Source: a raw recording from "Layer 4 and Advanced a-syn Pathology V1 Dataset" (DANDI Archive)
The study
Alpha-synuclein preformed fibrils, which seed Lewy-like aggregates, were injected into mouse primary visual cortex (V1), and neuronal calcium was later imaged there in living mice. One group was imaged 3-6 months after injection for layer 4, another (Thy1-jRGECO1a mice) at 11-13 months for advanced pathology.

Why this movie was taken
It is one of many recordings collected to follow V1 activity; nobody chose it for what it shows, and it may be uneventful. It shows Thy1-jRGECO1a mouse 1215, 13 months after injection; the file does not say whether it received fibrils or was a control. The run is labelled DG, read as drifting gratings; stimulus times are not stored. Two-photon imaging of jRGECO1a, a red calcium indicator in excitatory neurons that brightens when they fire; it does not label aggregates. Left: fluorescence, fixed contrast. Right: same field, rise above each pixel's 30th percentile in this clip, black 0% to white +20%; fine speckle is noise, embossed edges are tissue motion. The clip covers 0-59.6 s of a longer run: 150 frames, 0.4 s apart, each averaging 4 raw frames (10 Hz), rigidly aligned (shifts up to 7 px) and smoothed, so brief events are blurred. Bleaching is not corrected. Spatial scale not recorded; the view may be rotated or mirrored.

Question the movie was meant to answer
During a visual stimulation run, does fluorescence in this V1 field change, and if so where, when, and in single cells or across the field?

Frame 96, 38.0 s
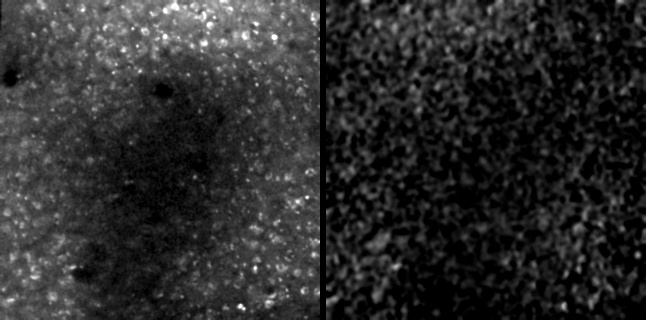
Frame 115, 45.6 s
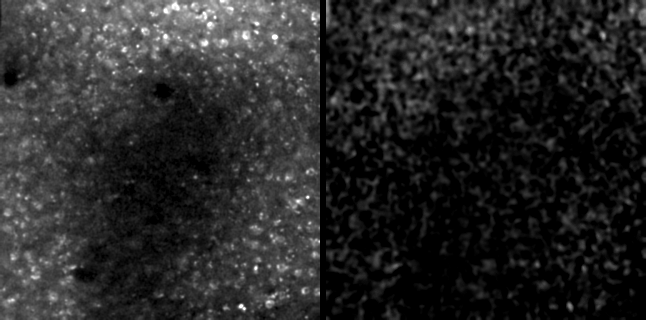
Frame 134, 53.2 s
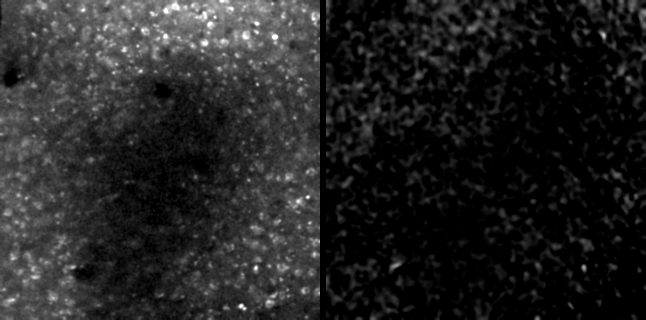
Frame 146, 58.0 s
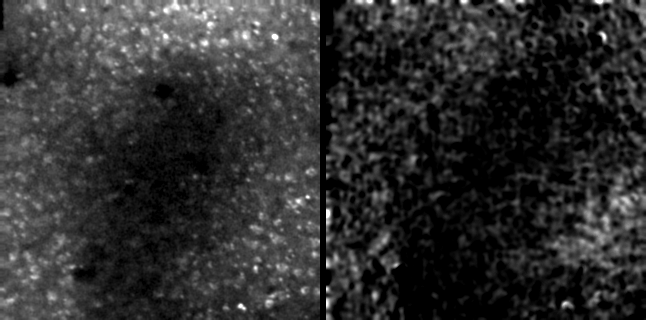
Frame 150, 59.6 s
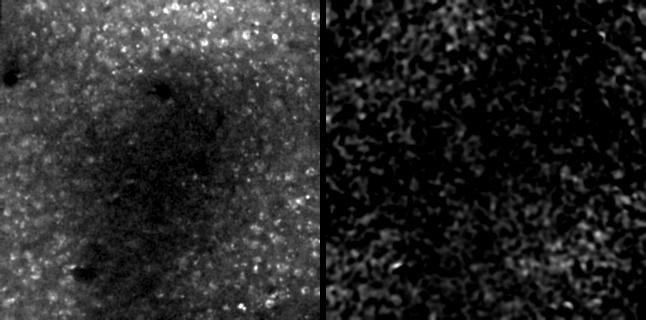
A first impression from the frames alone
Local neuropil patch pulses about four times at roughly 4 s intervals while the rest of the field stays low. The patch is raised at 43.6-44.0 s, 47.6 s and 51.6-52.4 s. The contact sheet adds a fourth rise at 56.0 s, which the notes treated only as a faint lift on the opposite side. From 47.6 s it is nearly the only bright region, and somata are crisp at 47.6 and 51.6 s, so jolts or a global focus shift fit poorly. Dendrites and axons in one part of V1 are probably driven once per stimulus cycle. Orientation preference in mouse V1 is largely intermingled, so a response confined to a patch would need retinotopy, clustered axonal input or local state. The sharp inner border lies where the tissue becomes dim, so display damping may sharpen it.

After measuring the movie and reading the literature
Visual cortex glow follows a 4-second rhythm
A corner of the imaged visual cortex brightens by about 4% every 4 seconds in three late pulses, as the strongest part of a wider 4-second rhythm detected in three of four grating runs, so it is probably an ordinary response to a repeating visual stimulus, although the stimulus times needed to prove that are not stored.

What cannot be tested comes first: stimulus times are not stored, so no response here can be tied directly to a grating, and fibril status is unknown.

The first reader saw a lower-left patch of visual cortex pulse about four times, roughly 4 s apart, while the rest stayed low. Three of four pulses are clear: without display damping the patch reaches 4.2-4.7% at 43.6, 47.6 and 51.6 s. The fourth is about half as large and not local.

Two parts of the description change. The rhythm is not only late: over the clip a 4-s fold explains a third of the patch's variance, and it is weaker but present in the first 40 s (p 0.02). Nor is it purely local: centre, lower-right and upper-left share it, though not upper-right, and it grows toward the lower edge on both sides. Corner dominance is clear in only three late pulses, as a gradient. Bright cell bodies rise as much as the tissue between them, so a neuropil-only label is unproven.

Three of four grating runs, from two mice, fold at 4.0 s and at none of six neighbouring periods. Peaks fall 0.5-1.0 s into each 4-s block counted from run start, a modest agreement (p 0.046). A programme started with the recording would do this, but that is inference. The negative runs weigh little: the rhythm was not detected globally in two spontaneous runs or in mouse 1160, yet a similar rhythm added to them was often missed, and always in 1160. Some isolated tests in them were nominally positive, and the main clip's phase drifts.

Artefacts explain little. Vertical shift shares the patch's 0.25 Hz phase, but no motion measure folds at 4 s, a half-pixel shift changes the patch by under 0.1%, and the rhythm survives motion regression. The top vessel shows none; two other vessels slightly exceed noise, so a small light leak remains possible. Averaging and smoothing blur events but do not create a 4-s period; the excerpt holds only 15 cycles.

Grating-evoked, coherent neuropil in mouse V1 is known (PMC5519560), as are visual responses and stimulus-frequency maps in Thy1-jRGECO1a mice (PMC6181368). No source paper was found. What remains new is only an unexplained corner preference in three pulses of one movie. Most likely this recovers the hidden stimulus cycle.

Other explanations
1. Monitor light leaking into the detector (about 7% as main cause). For: would share the stimulus period; much of the field carries 1-2 counts whatever its brightness (intercept 1.20, r 0.15), and 2 of 3 vessels fold slightly above noise. Against: top vessel 0.25 counts, inside noise; corner 3.7-4.7; lower-left vessel pulses 0.5, 1.5, 3.1, 1.2 against 6.6, 4.4, 5.5, 2.9 counts in tissue on its left, though tissue on its right is as low as the vessel (2.5, 0.7, 1.3, 0.5). A small leak is not excluded.
2. Tissue motion or depth change (about 5%). For: motion terms explain 30% of patch variance in one regression; vertical shift has some 0.25 Hz power and the same phase as the patch (3.56 s against 3.57 s); larger field-wide events near 8, 19, 36 and 58 s coincide with lost sharpness. Against: shifts and sharpness do not fold at 4 s in any of 6 movies (p at least 0.07); 0.5 px gives at most 0.08%; the fold survives. A small pure depth change is not measured.
3. Chance or slow spontaneous or arousal fluctuation (about 7%). For: patch follows the rest of the field (r 0.76); spontaneous controls insensitive. Against: exact 4.0-s period in 3 of 4 grating runs.
4. Blood-volume change (about 1%): not tested; rise and fall within about 1.5 s fits poorly (inference).
5. Fibril-related local change: no evidence; injection status unknown.

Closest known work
Nearest: PMC5519560 (opened, checks, passages): neuropil in mouse V1 layer 2/3 responds strongly to drifting gratings, more reliably than neighbouring somata, and coherently over at least 200 um. Same: grating-driven, spatially coherent tissue signal. Differs: OGB/GCaMP6s, known stimuli, no fibril model; no corner patch described in the passages read. Left as new: only a corner preference in 3 pulses of 1 movie, unexplained.
PMC6181368 (opened, a check, passages): Thy1-jRGECO1a mice show grating responses in V1 cells and widefield retinotopic maps from power and phase at the stimulus repetition frequency. Same: mouse line type and frequency-locked analysis. Differs: timed stimuli, cell-body two-photon analysis.
PMC8643497 (opened, a check, searched passages): alpha-synuclein fibrils in striatum, cortical GCaMP6s; no visual stimulation protocol in the returned passages.
PMC7092962 (not opened; abstract): V1 responsiveness varies with depth, a possible reason for a gradient in a tilted plane.

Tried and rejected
Display damping as the source: rejected with undamped dF/F. Motion as the whole cause: rejected (a check failed on a function argument). Uniform light leak as main cause: disfavoured. Neuropil-only response: not supported. Strictly local event: rejected. Corner excess over the rest: a three-pulse comb starting at frames 110-111 gives 2.7-2.8%, highest of all start positions (SD 1.14), but post hoc and starts one cycle apart overlap. Reading mouse 1160 as a true negative: rejected by injection. Reading the spontaneous runs as strong negatives: rejected by injection.
Processing: the 4-frame averaging and 1-2-1 smoothing blur brief events but cannot by themselves make a 4-s period, and similarly processed movies show none at neighbouring periods; the 59.6-s excerpt holds only about 15 cycles, alignment of up to 7 px could affect edges (patch trimmed by 5-8 px), and 10 Hz data and the rest of the run were not available.

